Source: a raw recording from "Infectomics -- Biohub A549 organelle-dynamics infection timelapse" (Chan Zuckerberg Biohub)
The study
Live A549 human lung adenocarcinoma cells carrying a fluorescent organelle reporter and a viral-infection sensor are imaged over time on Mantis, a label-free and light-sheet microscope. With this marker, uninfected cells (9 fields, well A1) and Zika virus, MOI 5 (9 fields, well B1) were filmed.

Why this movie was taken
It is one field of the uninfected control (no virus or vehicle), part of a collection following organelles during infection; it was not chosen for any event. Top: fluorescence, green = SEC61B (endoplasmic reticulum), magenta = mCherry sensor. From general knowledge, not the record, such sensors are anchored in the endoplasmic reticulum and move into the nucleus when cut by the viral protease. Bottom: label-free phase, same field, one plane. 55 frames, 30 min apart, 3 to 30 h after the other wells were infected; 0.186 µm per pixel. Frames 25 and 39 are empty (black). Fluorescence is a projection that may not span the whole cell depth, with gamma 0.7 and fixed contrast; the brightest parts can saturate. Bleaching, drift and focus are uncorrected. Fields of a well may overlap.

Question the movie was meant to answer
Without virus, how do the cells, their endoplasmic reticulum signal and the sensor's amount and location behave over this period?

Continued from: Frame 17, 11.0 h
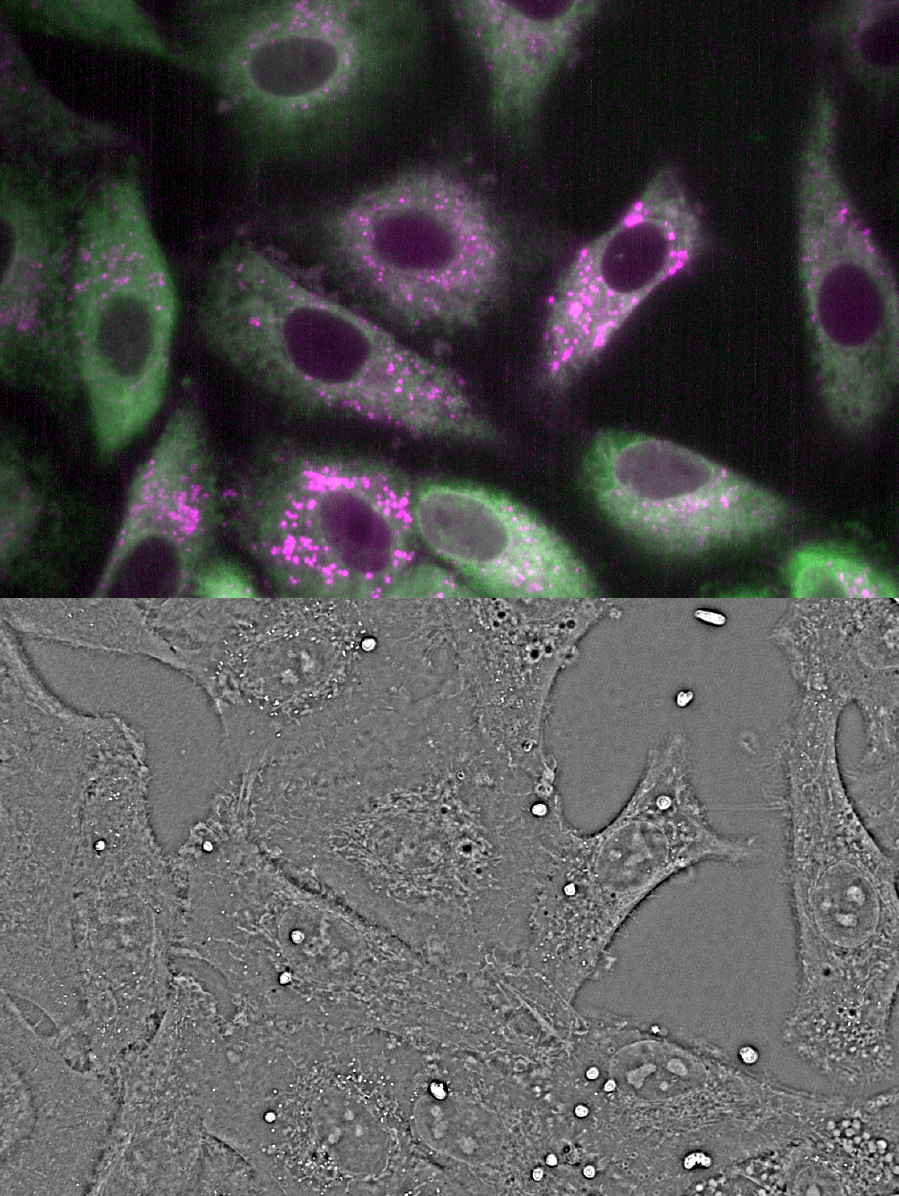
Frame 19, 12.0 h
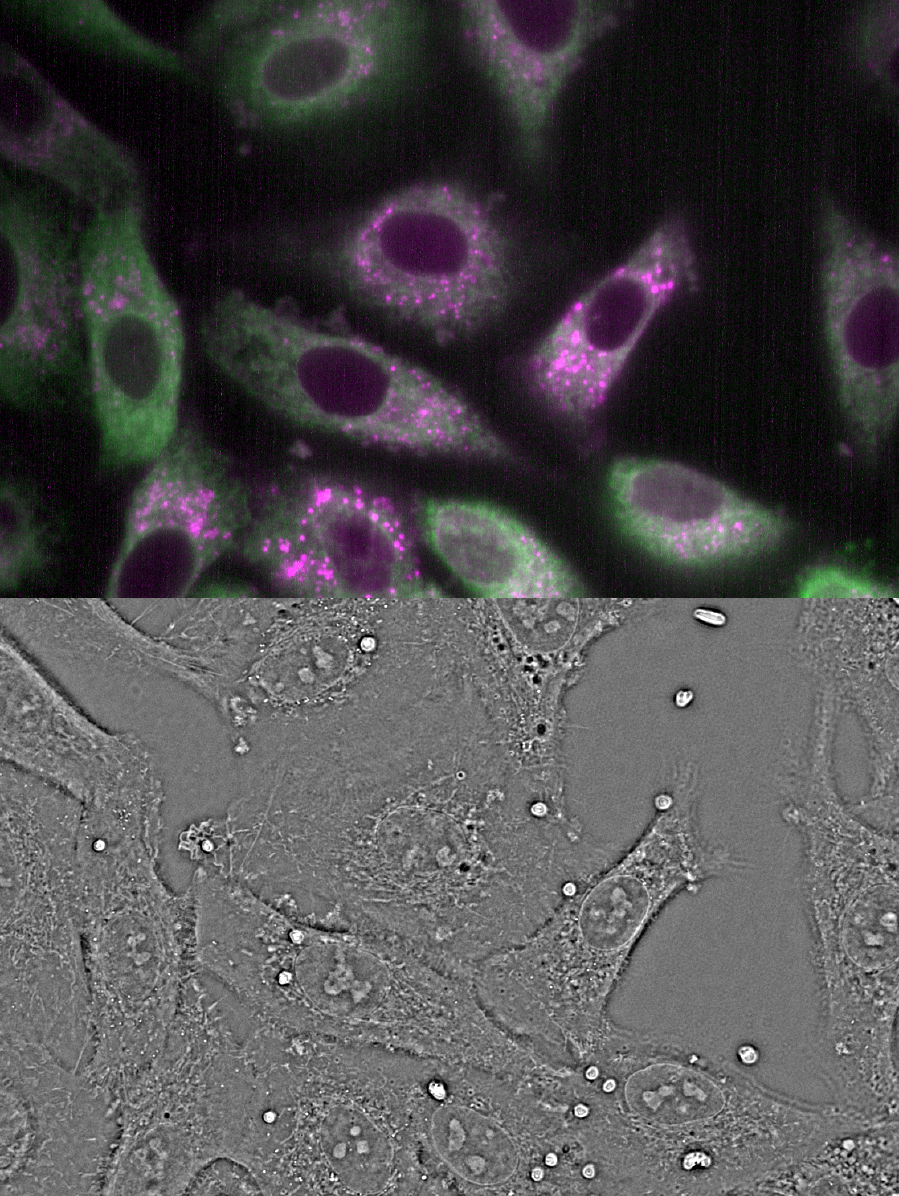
The small cell has committed to its lower side. Its right-hand arm shortened by 11.5 h and is almost gone by 12.0 h, leaving a fan of retraction fibres, while the lower lobe spread into a broad lamella with a smooth, arched front against the elongated cell. The nucleus and many sensor bodies followed, so this is now net movement rather than probing. Actin probably drives the front while myosin pulls in the rear.

Neighbours are moving too. The elongated cell withdrew its upper-left end, stranding ruffled remnants and fibres; the right-hand cell shifted away as its upper process thinned; and a spindle-shaped cell entered at the upper left. Cells shift by different amounts and in different directions, which a drifting stage cannot produce, so much of this is migration.

The central nucleus has stopped turning. SEC61B remains confined near it although phase shows the cell spread, so the focus has probably stayed high. Nuclear sensor haze shows no clear rise.

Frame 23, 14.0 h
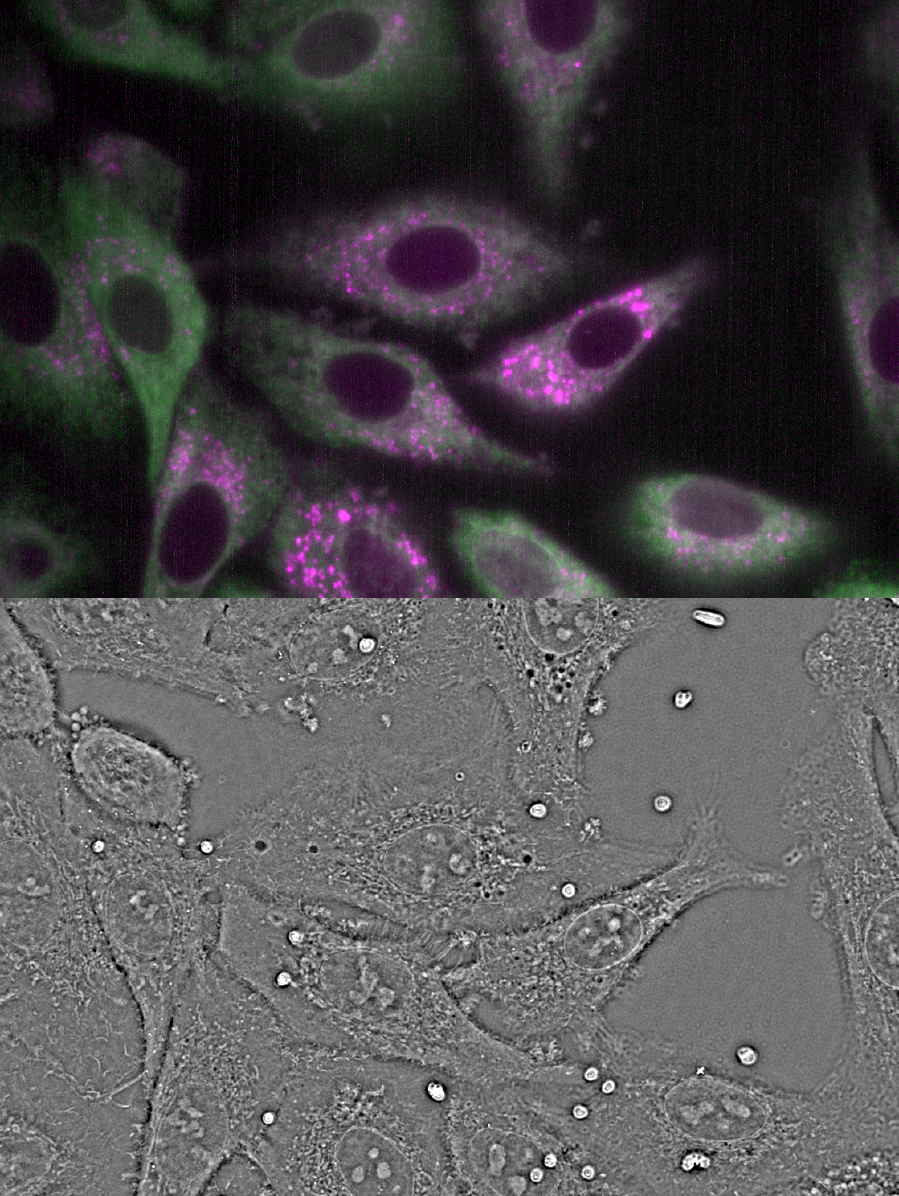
The spindle-shaped cell at the upper left has divided, showing that this uninfected population is cycling. It narrowed at 12.5 h, was a large sphere by 13.0 h, and had become two smaller round cells by 13.5 h. The daughter inside the field is already flattening at 14.0 h. Rounding probably reflected loosened adhesions, cortical tension and osmotic swelling. SEC61B was dim in the rounded cell, probably because much of it lay outside the imaged depth, so ER reorganisation during mitosis is not resolved. The visible daughter has some sensor puncta.

My 12.0 h reading that the small cell was committed to its lower side was premature. Its downward tail lasted until 13.0 h, then a pointed tip formed between the central and elongated cells as the nucleus swung toward horizontal. Its opposite process now extends close to the right-hand cell.

The central cell's ER and sensor puncta now stretch along its long axis, while the left bright cell has drawn its lower end into a tail. No interphase nucleus clearly gains sensor.

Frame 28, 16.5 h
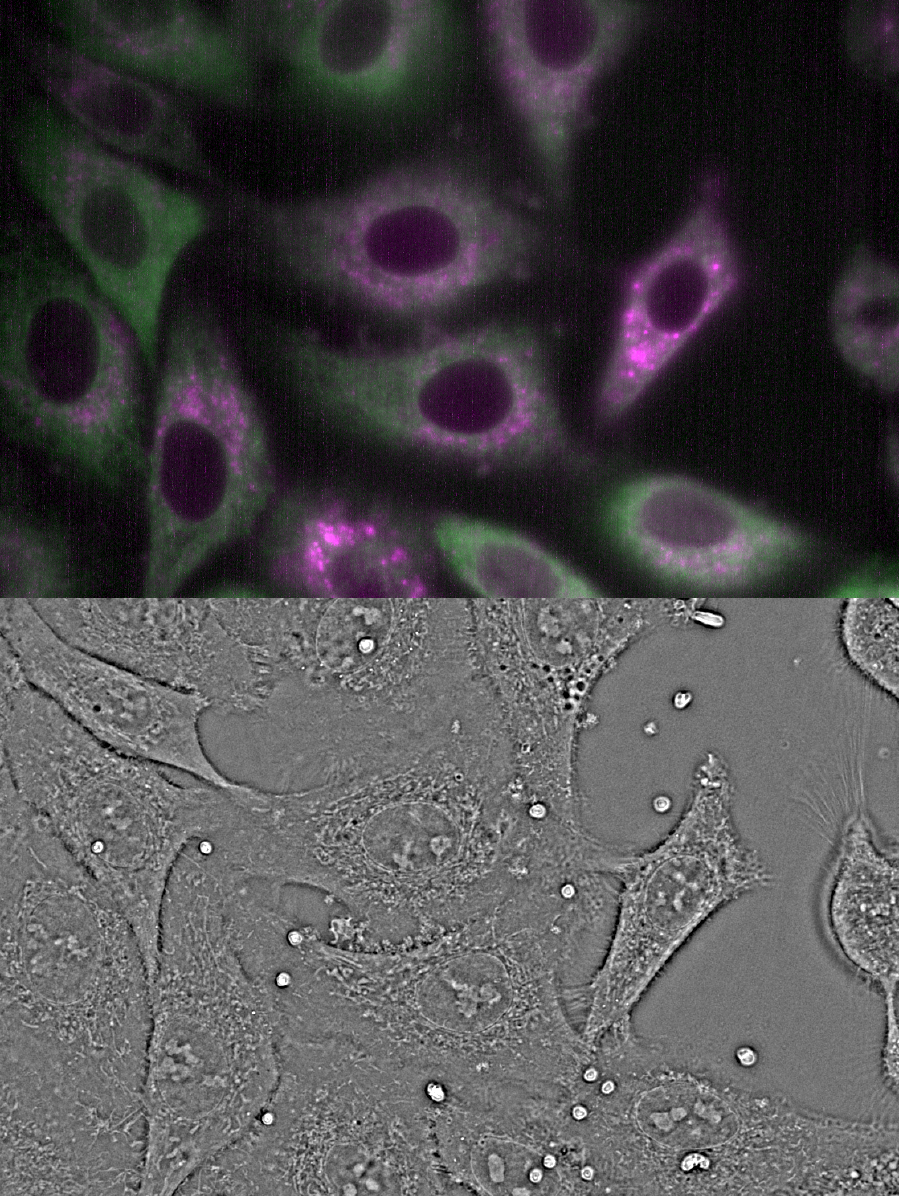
The cells are exchanging positions while the new daughter re-enters the interphase sheet. Still compact at 14.5 h, the daughter had flattened by 15.5 h and sent out a long tail that now reaches the central cell, as focal adhesions and stress fibres presumably reassembled after mitosis.

The small cell has withdrawn from between the central and elongated cells. Fine strands bridged the gap at 14.5 h; by 15.5 h the cell had swung upright, with processes at both ends. The elongated cell's nucleus and sensor puncta advanced toward the vacated space as its pointed front broadened, perhaps through release of contact inhibition.

The right-hand cell narrowed by 16.0 h, then contracted abruptly into a compact body with long retraction fibres above and a thin tail below. It may be rounding for mitosis, but simple rear release or stress remains possible.

Puncta blur across cells at 16.5 h, so focus probably shifted; no interphase nucleus clearly gains sensor.

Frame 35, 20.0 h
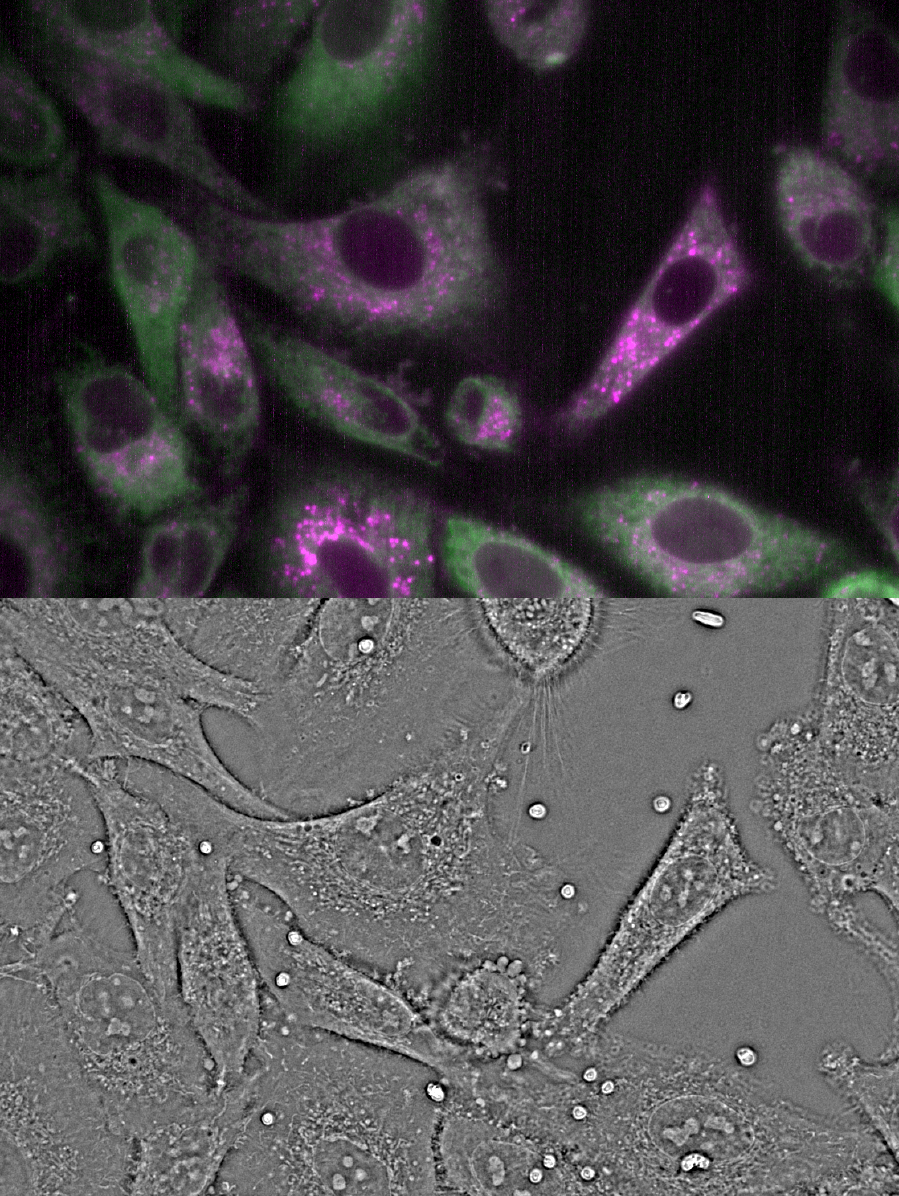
The population has entered a burst of divisions, so this uninfected sheet is proliferating strongly. The right-hand cell's contraction at 16.5 h now looks like mitotic rounding: by 17.0 h two small bodies lay in its place, and they spread again from 17.5 h. The far-left cell followed: at 17.5 h it had drawn in on retraction fibres around a dark chromosome mass, and by 18.0 h two bodies had replaced it. The left bright cell, still elongated at 18.0 h, was two blebbing daughters by 18.5 h. The upright cell beside the elongated one was still spread at 18.0 h, held a dark chromosome mass at 18.5 h, and was two round daughters by 19.0 h. The elongated cell was then a teardrop with SEC61B and sensor puncta around a dark centre, probably chromosomes excluding the ER. It split by 19.5 h; one daughter has since flattened, while the other remains round and blebbing, as cortical contractility often persists after cytokinesis. The upper cell is now rounded on retraction fibres, perhaps entering mitosis.

Daughters inherit ER and sensor puncta, and SEC61B again outlines dark nuclei. Even after nuclear envelope breakdown, no reformed nucleus clearly retains sensor. The small cell stays undivided, its sensor bodies filling its lengthened lower lobe.

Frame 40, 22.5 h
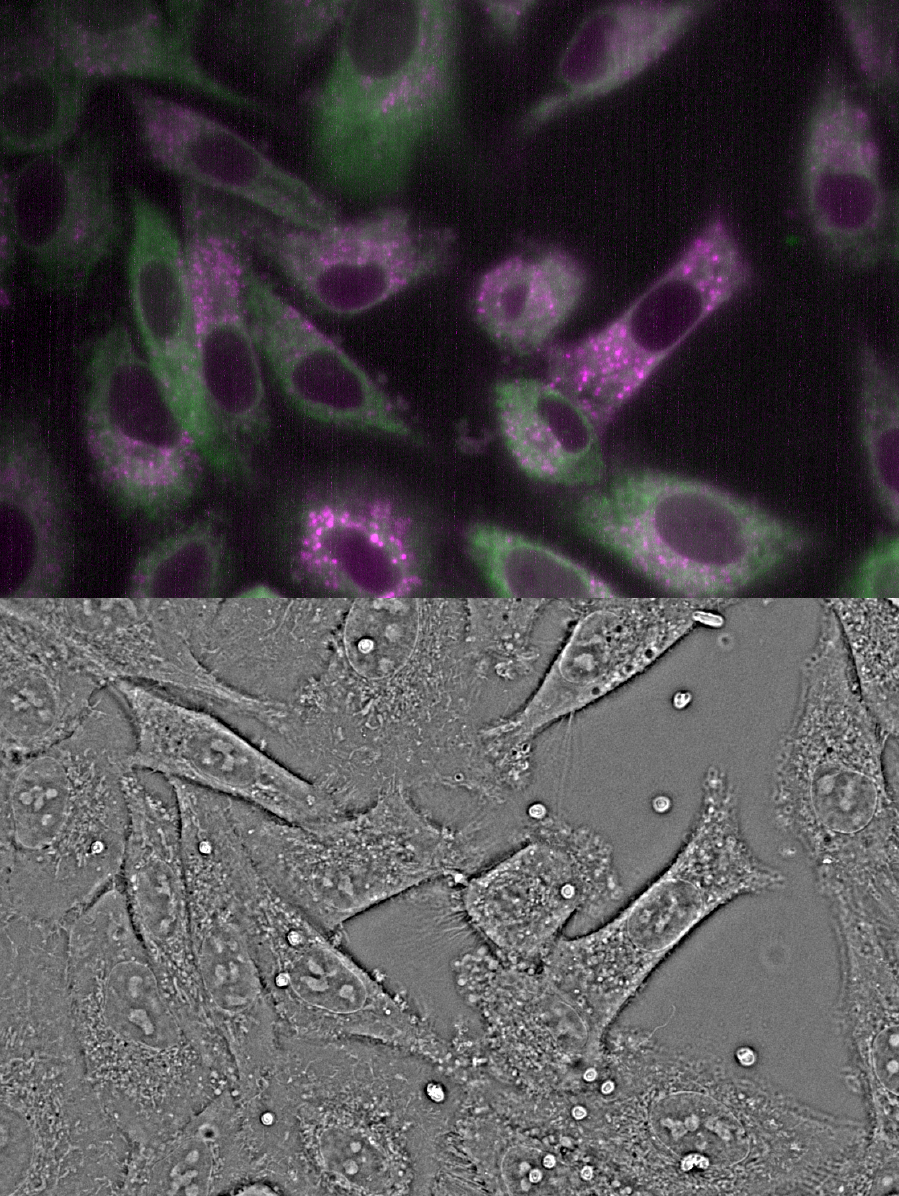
The division burst has reached the central cell, which kept a smooth, intact nucleus at 20.5 h. By 21.0 h it had pulled in its margins, and sensor puncta ringed an irregular dark centre, probably condensed chromosomes after nuclear envelope breakdown. It had cleaved into two blebbing daughters by 21.5 h, one still on a trailing process, so it divided without being caught as a full sphere. By 22.5 h the daughters have moved apart; the one nearer the small cell remains more compact.

The elongated cell's round daughter stretched at 20.5 h and rounded up again before spreading by 22.5 h, so its adhesions re-formed unevenly. The rounded upper cell has become a spindle, and may have divided with a sister out of view. The small cell, still undivided, has broadened its lower lobe against the new daughters.

Daughters share the ER and puncta. A faint sensor haze is visible in some reformed nuclei, refining my 20.0 h statement, but it is no stronger than in neighbouring interphase nuclei.

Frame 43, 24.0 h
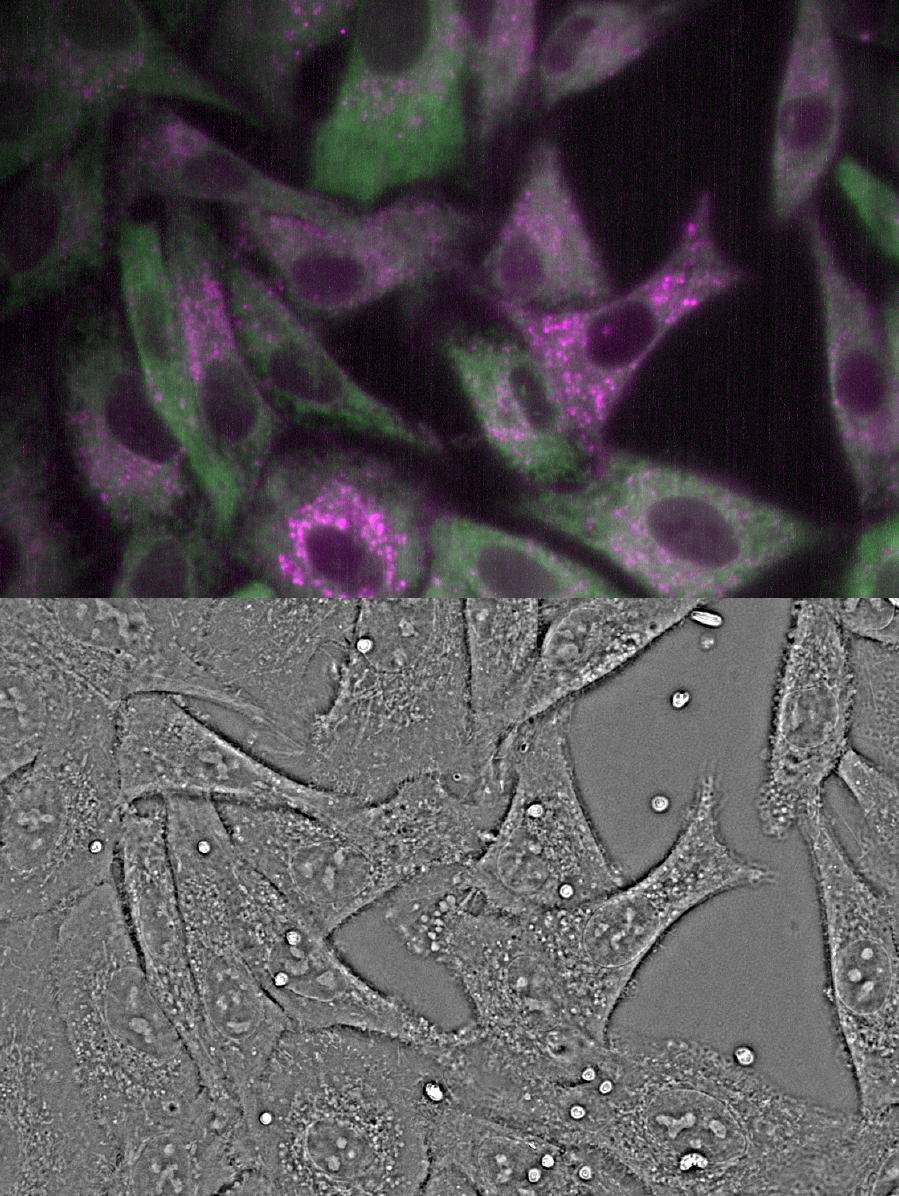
The sheet is recovering from its division burst, and no new division is visible. The central cell's compact daughter has rejoined its neighbours: angular at 23.0 h, it had spread by 23.5 h and is now a triangle whose pointed top reaches the spindle cell above. Its small nucleus has visibly enlarged, probably as chromatin decondenses and nuclear import resumes after mitosis. The elongated cell's later-spreading daughter has advanced a ruffled, SEC61B-filled lobe into the gap on its far side. It now lies against the small cell, whose upper end has narrowed into two thin arms with a concave edge between them, as tension between adhesions would produce.

At the right, two cells have narrowed into spindles and are migrating the same way, one behind the other.

The coarse-puncta cell below keeps its sensor ringed around the nucleus. The sensor spot over the small cell's nucleus, traceable at low contrast since 5.0 h, has begun to brighten. It has stayed on the same side of the nuclear centre through these 19 h as the cell moved and reshaped, which favours a structure in or attached to the nucleus over a passing lysosome. Diffuse nuclear signal has not clearly risen in this or any other cell.

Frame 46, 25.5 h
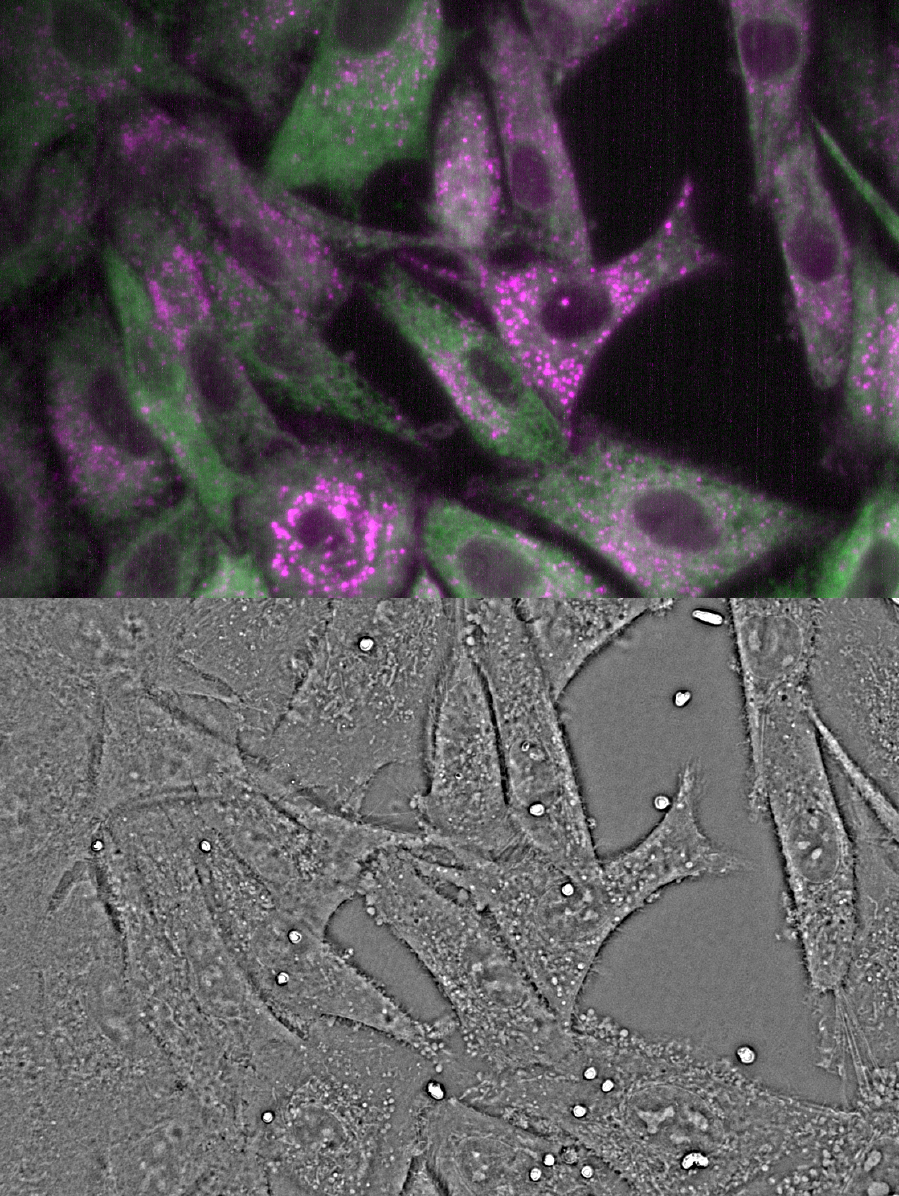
The daughters are still sorting out their places after division, and no new division is visible. The central cell's triangular daughter has drawn back from the small cell's upper edge, its nucleus moving up as it lengthened into a column. Beside it, a neighbour pushed down a narrow tip by 24.5 h that filled into a broad, SEC61B-rich end by 25.5 h. The other central daughter shifted the opposite way, leaving a thin SEC61B-containing process behind, as a still-attached rear would.

At the right, the lower spindle kept its tail until 25.0 h, then released it, stranding retraction fibres as the body advanced. Tension probably built until adhesions failed. Both spindles continue the same way, the lower one closing on the upper.

The small cell's sensor spot has become several times brighter, from 24.5 h, without leaving its place over the nucleus while cytoplasmic puncta rearranged. It carries little matching SEC61B signal, so a fold of the ER-continuous nuclear envelope fits less well than an intranuclear body or a lysosome held in a nuclear pocket. A shift in depth could brighten it, or sensor may be accumulating there. The diffuse haze has not clearly risen, arguing against general sensor release.

